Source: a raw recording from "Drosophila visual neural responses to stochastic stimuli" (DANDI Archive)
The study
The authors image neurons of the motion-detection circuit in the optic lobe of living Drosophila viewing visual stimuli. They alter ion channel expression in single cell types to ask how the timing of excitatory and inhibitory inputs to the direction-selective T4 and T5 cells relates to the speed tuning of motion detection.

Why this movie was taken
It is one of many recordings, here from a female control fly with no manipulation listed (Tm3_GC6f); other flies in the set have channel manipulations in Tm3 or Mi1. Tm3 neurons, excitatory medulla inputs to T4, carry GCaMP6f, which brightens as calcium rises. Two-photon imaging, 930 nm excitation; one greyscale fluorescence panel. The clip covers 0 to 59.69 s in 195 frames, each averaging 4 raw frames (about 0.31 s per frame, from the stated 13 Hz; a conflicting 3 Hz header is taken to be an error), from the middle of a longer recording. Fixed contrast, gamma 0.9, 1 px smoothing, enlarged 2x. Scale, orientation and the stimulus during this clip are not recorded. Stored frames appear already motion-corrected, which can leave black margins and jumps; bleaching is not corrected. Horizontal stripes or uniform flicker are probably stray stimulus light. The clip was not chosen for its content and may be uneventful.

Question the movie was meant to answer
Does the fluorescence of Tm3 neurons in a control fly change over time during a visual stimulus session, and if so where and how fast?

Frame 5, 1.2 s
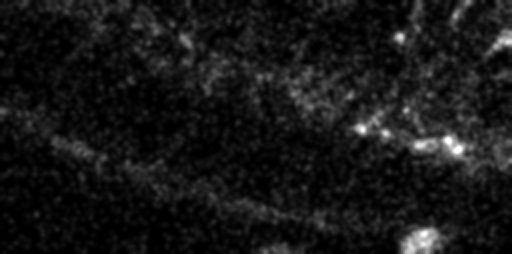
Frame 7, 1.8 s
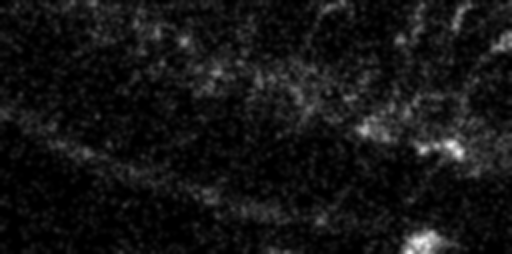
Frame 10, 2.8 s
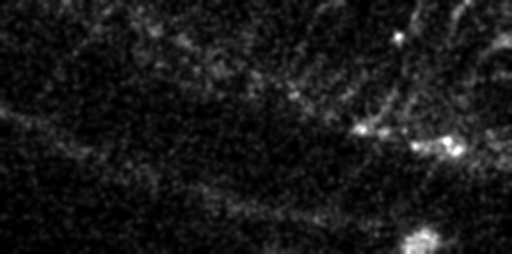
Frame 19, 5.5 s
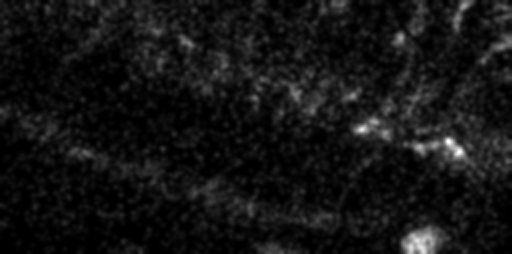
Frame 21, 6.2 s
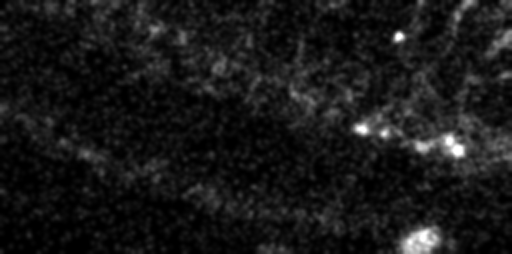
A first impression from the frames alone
Two Tm3 layers rise together weakly about every 10 s, by a larger fraction in the lower layer. According to the notes, both bands rose six times, on average by about 12% in the lower and 9% in the upper, with background flicker increasing in the same periods. A shared rise across columns and two layers fits calcium entry driven by a repeated wide stimulus. The lower layer may be nearer the output terminals, where voltage-gated calcium entry could be larger. Stray light is the main rival: a fixed amount of added light gives a larger percentage in a dimmer band. Subtracting the background left the rise, which favours calcium but does not exclude movement. The response is also small for a control, since another control in this set is described as far stronger.

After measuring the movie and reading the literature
Motion-circuit neurons brighten every ten seconds, as expected
In this control fly two bands of labelled visual neurons brightened weakly together in six of six ten-second cycles, most likely because a stimulus was switching on and off, but the claim that the lower layer responds more depends on where one measures and fails in two of three other flies.

Three decisive tests could not be run: matching to the stimulus log, a display-off recording, and a calcium-insensitive marker. What follows separates what is seen from the cause, which is inferred.

Tm3 cells carry light-increment signals through the medulla to T4, so repeated trials should raise calcium across many columns and along the cell. Seen here: both faint bands brighten in six of six epochs, with a period of 9.8-9.9 s and nearly equal phase, by about 12% in the lower and 7% in the upper band after background subtraction. The result stands when each band is timed from the other and exceeds correlated noise. In other flies a rhythm of 10-10.4 s passes the same test in three of five movies; it fails over the full clip in the cac RNAi fly and is absent in the slo-overexpression fly. A similar clock in four animals suggests a trial structure.

The gap between the bands also gains about one unit and flickers more in high phases, so some stray light is likely. It is not the main source: the lower band gains 2.2 to 6.4 units as baseline rises from 26 to 70. In-plane shift differs by under a quarter pixel, and the rise survives regression on shift, a focus proxy and background. Axial movement is untested, and a bright spot and strip that dim in most epochs leave it open. Frame averaging could not create this pattern except by aliasing display flicker, which would be uniform.

The layer claim fails. The lower band leads in five of six epochs with one upper region and in one of six with another; elsewhere it leads in 7 of 7, 0 of 6 and 0 of 3 cycles. Its mechanism is doubtful too: cell-body-like blobs beyond the lower band suggest, without proving, that this is the distal input side, not the output side.

One side finding: a strip at the edge of the upper band dims in two of three controls (7 of 7 and 5 of 6 cycles), but rises in the third and in slo RNAi. Focus or an off-target cell may explain it.

The source paper could not be opened; its abstract concerns responses of such cells. Tm3 light responses are cited in PMC5435463, and layer-dependent calcium responses of C2 and C3 are in PMC13211874. The rise is ordinary, and nothing new is shown.

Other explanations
STRAY STIMULUS LIGHT as the whole rise, about 3%. For: the gap gains 0.8-1.0 unit and flickers more. Against: bands gain 4-5 units, the gain scales with baseline, strip and spot fall. It may supply up to about 20-25% of the raw rise.
MOVEMENT OR FOCUS as the whole rise, about 9%. For: flicker is larger in high phases; strip and spot dim as bands brighten. Against: in-plane shift differs by at most 0.23 px between phases, the rise survives regression, and the period recurs in 3 of 5 other flies. Stimulus-locked axial movement is untested.
SPONTANEOUS NETWORK RHYTHM, about 3%. For: the rhythm is missing or irregular in 2 of 5 other movies. Against: periods of 10-10.4 s in 3 other animals.
LOWER LAYER GENERALLY RESPONDS MORE, about 5%. For: 7 of 7 cycles in 15982281; 5 of 6 here with one region. Against: 1 of 6 here with the other region, 0 of 6 and 0 of 3 in two other movies.

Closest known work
PMC5435463 (opened at passages): nearest for the shared rise. It cites electrophysiological light responses of Mi1 and Tm3. Same: Tm3 is light-driven. Differs: no calcium imaging by layer. Left as new: nothing beyond another recording.
PMC13211874 (opened at passages): nearest for the layer claim. C2 and C3 calcium responses to full-field flashes are weaker in proximal medulla layers. Same: calcium amplitude depends on layer within a columnar cell type. Differs: other cells, known stimulus. Left as new: a Tm3 layer rule, which the present data do not support.
PMC8371135 (opened at passages): Tm9 and CT1 terminal GCaMP6f responses; CT1 responses include decreases. Other cells, lobula.
PMC7655108 (opened at passages): subcellular localisation of channels and receptors, with Mi1 and T4/T5; no functional Tm3 layer test.
PMC11450186 and PMC6338461, opened at passages: no Tm3 layer responses in the passages seen.
Yang et al. 2016, remembered as comparing voltage and calcium across medulla layers, was not found: a lead only.

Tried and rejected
Uniform light as main cause: rejected, gain scales with baseline. In-plane motion: rejected. Correlated noise: rejected here and in 3 of 5 other movies. Layer rule: rejected. Circular epoch choice: repeated with one band timing the other, same result. An earlier count of 4 of 5 repeating movies was cut to 3 of 5 because the cac RNAi movie failed the full-clip test.
PROCESSING: four-frame averaging (0.31 s) and 1 px smoothing cannot by themselves make a 10 s rhythm. Averaging could alias fast display flicker into a slow beat, but that would be uniform and not scale with baseline. Display clipping is negligible. Motion correction was done before storage and its effect is unknown. The one-minute excerpt holds only six cycles, so the rest of the session is untested. Regions were hand-drawn.

